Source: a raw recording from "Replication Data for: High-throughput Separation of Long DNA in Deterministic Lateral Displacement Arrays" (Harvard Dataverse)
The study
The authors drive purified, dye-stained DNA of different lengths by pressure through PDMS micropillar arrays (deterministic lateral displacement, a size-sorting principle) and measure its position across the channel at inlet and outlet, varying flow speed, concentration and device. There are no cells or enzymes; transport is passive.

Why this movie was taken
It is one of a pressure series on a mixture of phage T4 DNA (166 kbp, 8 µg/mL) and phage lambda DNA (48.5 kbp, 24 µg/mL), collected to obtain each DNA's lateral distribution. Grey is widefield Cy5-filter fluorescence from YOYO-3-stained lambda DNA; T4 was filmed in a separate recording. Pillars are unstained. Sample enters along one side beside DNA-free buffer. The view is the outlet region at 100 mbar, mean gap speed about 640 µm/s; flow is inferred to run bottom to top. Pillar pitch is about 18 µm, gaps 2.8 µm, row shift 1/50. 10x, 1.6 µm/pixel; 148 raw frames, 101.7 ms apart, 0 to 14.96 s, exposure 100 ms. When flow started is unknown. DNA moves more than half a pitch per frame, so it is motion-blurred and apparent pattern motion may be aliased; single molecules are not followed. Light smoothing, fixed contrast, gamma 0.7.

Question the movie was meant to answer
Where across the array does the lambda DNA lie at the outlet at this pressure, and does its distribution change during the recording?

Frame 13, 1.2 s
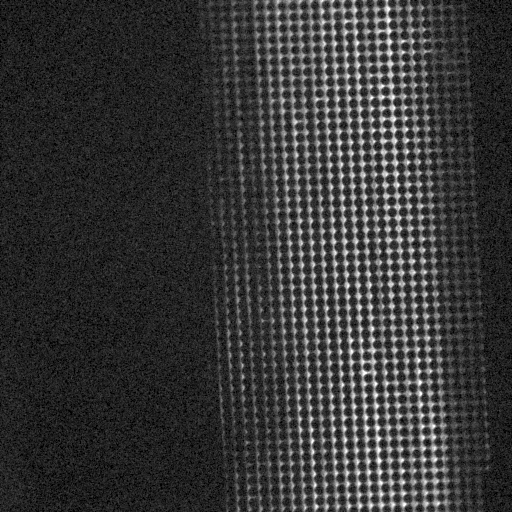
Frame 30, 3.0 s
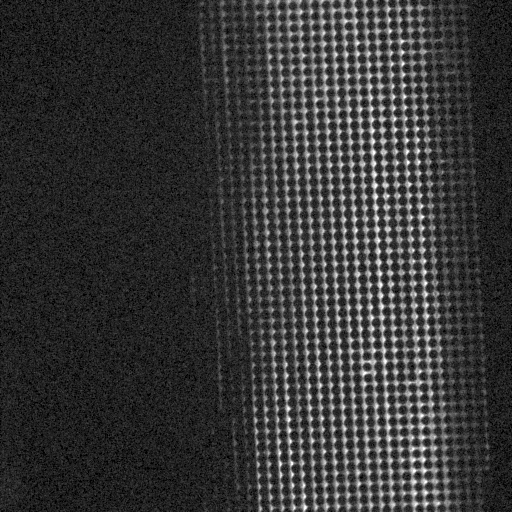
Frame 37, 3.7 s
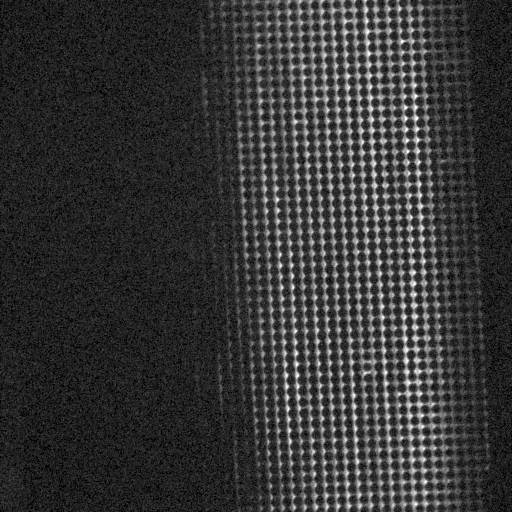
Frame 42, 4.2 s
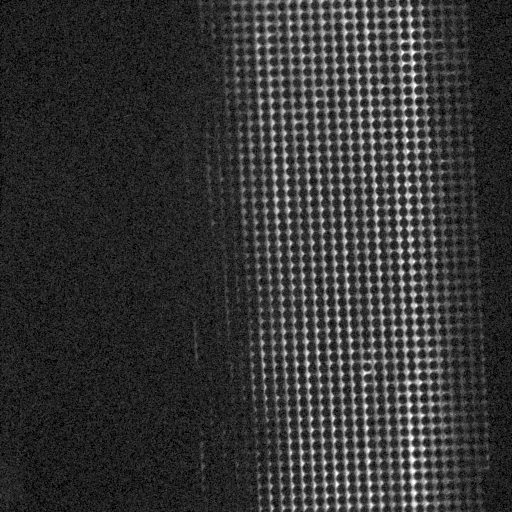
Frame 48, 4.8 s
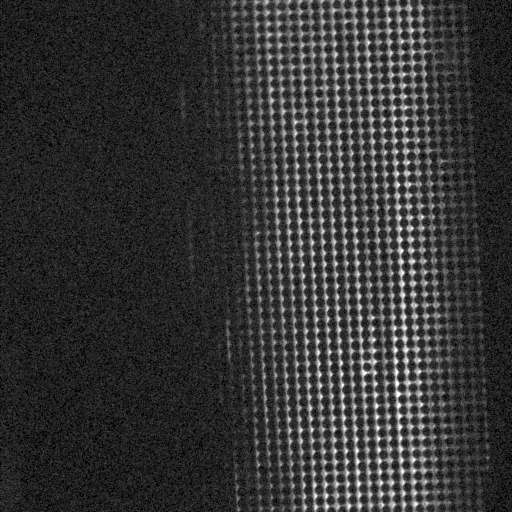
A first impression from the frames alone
Neighbouring lanes change in opposite directions while total lambda stays nearly constant. Seen in frames: lanes fill beside lanes that thin (clear near 3.0, 5.5, 8.8, 12.6 and 13.8 s), and these patterns arrive ready-formed and move downstream. The notes measured about 5% variation in total signal against about 16% in the shoulder. A uniform change in supply does not explain that. Inference: DNA is redistributed sideways farther up the array, either by elastic stress from stretched coils at far lower concentration than in reported DNA waves, or by an inlet boundary that wobbles sideways.

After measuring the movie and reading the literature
DNA lanes fluctuate, but neighbours rarely trade
Lanes of DNA leaving a pillar array brighten and dim, but in 18 of 19 neighbouring pairs the two lanes tend to rise and fall together and the total is no steadier than independent lanes would give, so the movie does not show DNA being swapped sideways between lanes.

What cannot be tested comes first: no inlet, dilute or bead recording was on offer, so where the DNA streaks form, and why, is untested.

The movie shows lambda DNA leaving a sorting array as some twenty lanes between pillar columns. The first reader saw lanes fill beside lanes that thin while the total hardly moved, and inferred sideways redistribution upstream.

The fluctuations are real. Lanes vary by a median 15% [18]. Patterns enter ready-formed, move about 29 px per frame without aliasing [12], and keep to their lane (0.74 over 457 px, no net hop) [22].

Opposition between neighbours is not the rule. In 18 of 19 pairs the lanes tend to move together (mean +0.39), and when both lanes are well off their means, 28% of 934 pair-frames are opposite where chance gives about half [31]. At the five times named, 3 to 7 of 19 pairs are opposite [31]; these are real to the eye but fewer than chance. The four other movies also show no excess, though in the three T4 movies the correlation is weak and vanishes after dividing by the total [18, 31].

Nor is the total specially steady. It varies by 4.9%, where independent lanes would give 3.5% [18]; elsewhere in the view or movie it is indistinguishable from independence [16, 27]. Summing many lanes explains the small total variation, and shoulder and core do not trade (r = -0.03) [22].

The test has limits. Exchange planted on the real lanes turned the neighbour correlation negative only at 15% of lane brightness; below about 10% it would stay hidden [32]. Against my reading, lanes eight or nine apart correlate at -0.20 at 100 mbar, though not at 200 mbar [27]; a sideways shift mode slightly exceeds chance at 200 mbar but not at 100 [22]; and fluctuation grows with pressure [18]. Right-hand neighbours tend to lag, which I cannot explain [31].

I infer uneven concentration made upstream and carried along columns, since the along-flow pattern is similar at two pressures while passing faster [18, 31]. An upstream elastic contribution remains possible.

The paper notes instabilities in this mixture's stream and in concentrated T4 above about 1 mm/s, and calls T4 stable near this speed [15]. The nearest opened paper, PMC10893274, ascribes similar stripes to concentration fluctuations and inlet focusing [28]. "Far lower concentration" needs care: lambda is at 0.62 and T4 at 0.53 of overlap [15], against about 4 there [24].

Blur and projection cannot produce +0.39 at 1% crosstalk [16], but reading selected stills can make chance opposed pairs look like a rule. What remains is a streaky DNA stream; redistribution is not supported.

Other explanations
1. Elastic instability farther up the array moving DNA sideways: about 25%, untested upstream. For: lane CV rises with pressure [18]; the caption's lowest De, 110 for lambda and 950 for T4, matches 640 um/s (inference), near the De of about 100-200 for wave onset at much higher concentration [15, 23]; C/C* is 0.62 for lambda plus 0.53 for T4 [15]. Against: neighbour exchange of 15% or more of lane brightness is excluded here, smaller exchange is not [32]; no shoulder-core exchange (r = -0.03) [22]; change within the view is shared positively by neighbours (+0.26, ratio 2.34) [27]; the paper calls C/C* 8.8 T4 stable at 630 um/s [15]. 
2. Inlet boundary wobbling sideways as a whole: about 8%. A shift mode holds 5.8% of lane variance at 100 mbar, within its null (2.1-6.8%), but 6.6% at 200 mbar, just above its null (2.6-5.9%) [22]. The -0.20 at 8-9 lanes could be a trace, not repeated [27]. 
3. Change common to all lanes (lamp, pressure, bulk supply): a small part. Amplitude mode 12.5% (null limit 11.4%) at 100 mbar and 13.3% (limit 9.8%) at 200 mbar [22]. 
4. Counting noise of single molecules: unlikely as main cause; my estimate is hundreds of lambda per cell in undiluted sample (established knowledge and inference). 
5. Artefact of view or processing. Widefield projection and the 100 ms exposure average depth and about 29 px of travel; crosstalk (about 1% [16]) cannot give +0.39, out-of-focus haze was not measured separately and could add a little. The still frames first read were an excerpt, in which isolated opposed pairs catch the eye.

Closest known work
Nearest: PMC10893274 (opened, passages): vertical stripes at lower flow speed in pillar arrays, put down by its authors to concentration fluctuations plus viscoelastic focusing in inlet channels; same look, differs in concentration (400 ug/mL lambda, C/C* about 4) and device; lane statistics not found in the passages read. 
PMC9611613 (opened, source): same device and mixture, reports stream instability and along-stream concentration variation; differs in speed (about 1-34 mm/s) and plots averaged distributions. 
PMC10603618 (opened, passages): lambda waves at 400 ug/mL, onset De about 100-200; differs in concentration and pillar shape. 
PMC5827740 (not opened, search listing only): viscoelastic fluid changes the critical size in DLD. 
Left as new: only that lane streaks are measurable at 0.6 mm/s near overlap concentration, a minor extension.

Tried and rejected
Fast fluctuations only: neighbours +0.16, separation 2 at -0.06, 9 at -0.11 [18]. Dividing by the total: neighbours +0.33 at 100 mbar, +0.22 at 200 mbar, about zero in T4 [18]. Halves of the movie: +0.39 and +0.24, with 1 and 3 negative pairs of 19 [27]. Opposite slopes instead of opposite levels: fewer than chance in 4 of 5 movies, at chance in T4 200 mbar (49.2%) [31]. Neighbour correlation at delays of 2-20 frames: no clear negative (lowest -0.04 at 100 mbar, -0.13 in T4 200 mbar) [31]. Shoulder-core exchange: none [22]. Change between bottom and top of view as swapping: neighbours share its sign [27]. Matching pressures for along-flow averaging: CV at 100 mbar stays 0.154 [27]. Corrected: an earlier draft's half-length of 180-200 px came from time times speed; the direct within-frame curves first cross half at about 104 px (0.17 mm) at both pressures and carry pillar modulation [31].

